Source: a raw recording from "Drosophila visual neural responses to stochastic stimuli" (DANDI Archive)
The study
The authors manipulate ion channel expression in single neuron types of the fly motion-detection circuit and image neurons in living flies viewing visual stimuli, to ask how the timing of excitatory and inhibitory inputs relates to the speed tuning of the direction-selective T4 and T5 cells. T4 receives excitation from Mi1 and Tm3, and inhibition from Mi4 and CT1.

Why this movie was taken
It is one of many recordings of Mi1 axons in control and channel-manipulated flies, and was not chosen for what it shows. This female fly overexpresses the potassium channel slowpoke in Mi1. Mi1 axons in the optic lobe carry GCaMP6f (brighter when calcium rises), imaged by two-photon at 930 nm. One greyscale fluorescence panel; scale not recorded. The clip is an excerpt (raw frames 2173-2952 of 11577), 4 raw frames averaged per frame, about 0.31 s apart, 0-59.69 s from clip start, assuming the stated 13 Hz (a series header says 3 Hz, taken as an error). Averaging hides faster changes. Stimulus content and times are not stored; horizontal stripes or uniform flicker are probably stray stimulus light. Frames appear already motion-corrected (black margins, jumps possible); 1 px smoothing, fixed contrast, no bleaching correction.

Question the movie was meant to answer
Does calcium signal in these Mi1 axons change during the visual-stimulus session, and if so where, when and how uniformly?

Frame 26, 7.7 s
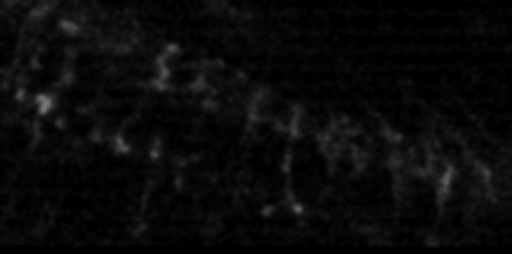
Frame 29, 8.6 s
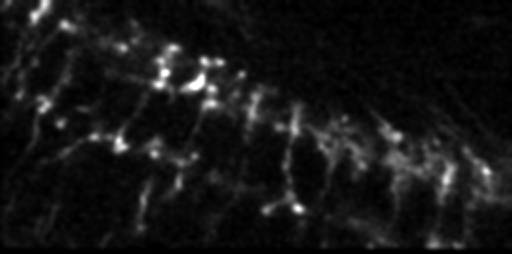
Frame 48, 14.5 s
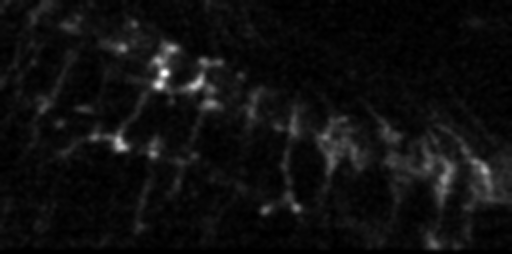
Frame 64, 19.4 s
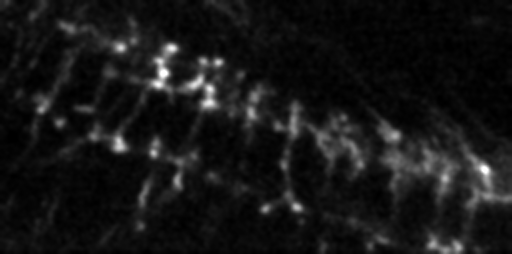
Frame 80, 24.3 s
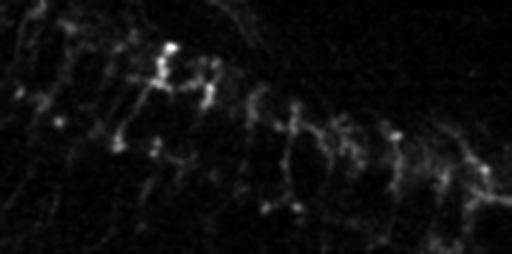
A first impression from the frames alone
One column raises calcium alone in low states, at a variable lead before the shared rise. Seen: varicosities in both tiers brighten near 8.0, 16.9, 27.1, 36.0 and 57.2 s while the rest of the row is low, and the column shows little extra signal during plateaus. The events lead the next shared rise by roughly 0.6 to 3 s, and none is clear at 45-48 s. A fixed response to a repeating stimulus should recur at a fixed phase and should not skip a cycle. Inference: the column may be suppressed by wide-field flicker and released at variable times, view something other than the main stimulus, follow the fly's own behaviour, or be a different cell type caught by the driver. The 16.9, 27.1 and 36.0 s onsets are in steady views and so are least open to focus error.

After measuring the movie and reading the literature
Row-end brain cells flash outside the shared rhythm
In one fly, a small group of labelled visual-brain fibres at the end of a row barely followed the slow rhythm of its neighbours and gave its own brief calcium rises in five of six cycles, mostly late in the quiet half; why is untested.

First, what could not be tested: the stimulus log, receptive fields, cell identity and the fly's behaviour are missing, and the source paper could not be opened. The cause is therefore undecided.

What is seen is one group in one fly. Mi1 neurons repeat once per visual column, and most of this row rises and falls together with a 10 s period. Stray-light fluctuation is larger in the high half (14.0 against 6.0 units), so that half is probably strong flicker. The row end differs: 4 of 32 segments have a plateau/low ratio below 1.3 while 27 of 32 have 1.92-4.01. This group gives its own rises in 5 of 6 quiet halves, spanning both tiers and a neurite. Four of 5 survive removal of view components, and the group is usually dimmer in matched-view frames, though a few matches are themselves event frames. The 36 s event is partial and the 27.1 s event is essentially one averaged frame. Averaging cannot create rises shared by separate varicosities, but a 60 s excerpt gives only six cycles.

Three claims of the first reader need narrowing. Activity is not confined to low states (9 of 53 low frames, 4 of 98 plateau frames; shift test p=0.19). Timing is not free: all six threshold onsets fall 2.6-4.9 s after the drop (p=0.008), which speaks against activity unrelated to the cycle. And the varicosities sometimes rise separately, so this is probably two or more cells.

In other movies, 0 of 5 show the same combination while the screen is lit. Poorly driven segments elsewhere lack these events: 10 of 32 in rec_15983228 have one low-state event frame in all, and 28 of 28 control segments have none, though that preparation may be insensitive. In rec_15983228 patches of columns do fire locally while the screen is dark, with dF/F of 4-11 and changing order, and not at that size once it is lit. Those columns later follow flicker weakly (1.15-1.40), so they are not off-screen cells, and a dim probe stimulus is not excluded. The control clip has no dark stretch, so genotype is untested.

My best reading is a weakly driven row-end group whose local events are held back during flicker and return late in the quiet half (about 45%). Spontaneous off-screen activity (25%) and an unrecorded local visual event (17%) remain open.

The nearest paper opened, PMC10882054, shows column-to-column differences in Tm9. PMC13211874 shows Mi1 plateaus and suppression by C2. What is left as new is only the quiet-half events of one Mi1 group. Interest is modest, since cells that follow a stimulus poorly are ordinary (established knowledge).

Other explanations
1. Off-screen or poorly driven group with spontaneous activity unrelated to the cycle (about 25%). For: 4 of 32 segments with ratio <1.3; skipped cycle; shift test p=0.19. Against: phase clustering p=0.008; weakly driven segments in other lit movies lack such events.
2. A local visual event seen by this group in the quiet half: a weak on-screen stimulus, a reflection, or the fly's own leg or antenna (about 17%). For: loose phase, retinotopically confined. Against: one skipped cycle. No stimulus or behaviour record; cannot be tested.
3. Another cell type caught by the driver (about 7%). For: little plateau. Against: two-tier varicosities on a neurite like the rest. Not testable.
4. Focus or motion artefact (about 3%). Against; the 36 s event is least secure.
Remainder about 3% unknown. Slowpoke dependence is a separate question and untested: the control and NaChBac clips have no dark stretch.

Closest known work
NEAREST: PMC10882054 (opened, passages read): columns of one type, Tm9, differ in function and wiring. Same: column-to-column difference within a type. Differs: Tm9, not Mi1; no quiet-state events in the passages read. Left as new: only the private quiet-half events in one Mi1 row-end group.
PMC13211874 (opened, passages read): Mi1 GCaMP6f axons show a transient and plateau to full-field light; C2 feedback suppresses Mi1. Same: plateau, a possible suppressor. Differs: no private events in the passages read.
PMC6823504 (opened, passages read): Mi1 at ~13 Hz under ~10 min full-field binary flicker on a panoramic screen. Same: cell type and likely stimulus class (this clip's stimulus is not stored). Differs: voltage or glutamate sensor; no flicker-ignoring columns in the passages read.
PMC7485980 (opened, passages read): no matching activity.
Pupal stimulus-independent activity is a lead from memory; searches ran out, so the spontaneous-activity literature was not checked.

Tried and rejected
Focus or view change: rejected for 4 of 5 events. Lateral shift: SD 0.6 px, no link seen. A wave along the whole row: not seen in the kymograph. Strict low-state restriction: rejected. Free timing: disfavoured by p=0.008 and p=0.042, not by the enrichment shift test, p=0.19. 'Off-screen cells generally show such events': not supported in lit stretches of other movies. The tile score of a check was only a screen, since it flags drift, frame edges and black margins. In rec_15982951 one segment (x160) has 2 low-state and 2 plateau frames with ratio 1.36, so it was not counted as a repeat. The Rayleigh approximation in a check was not used, because those events were preselected.
RAW-DATA HANDLING: 4-frame averaging and 1 px smoothing cannot create rises shared by separate varicosities but hide anything under 0.3 s and make the 27.1 s event one frame. There is no projection. The excerpt holds 6 cycles of a roughly 15 min recording (at the stated 13 Hz), so skip rate and phase are poorly estimated. Stored motion correction leaves ~0.6 px jitter. The display scale is fixed, and event values (to ~2,330 in the spot means) are below its 3,805 ceiling.

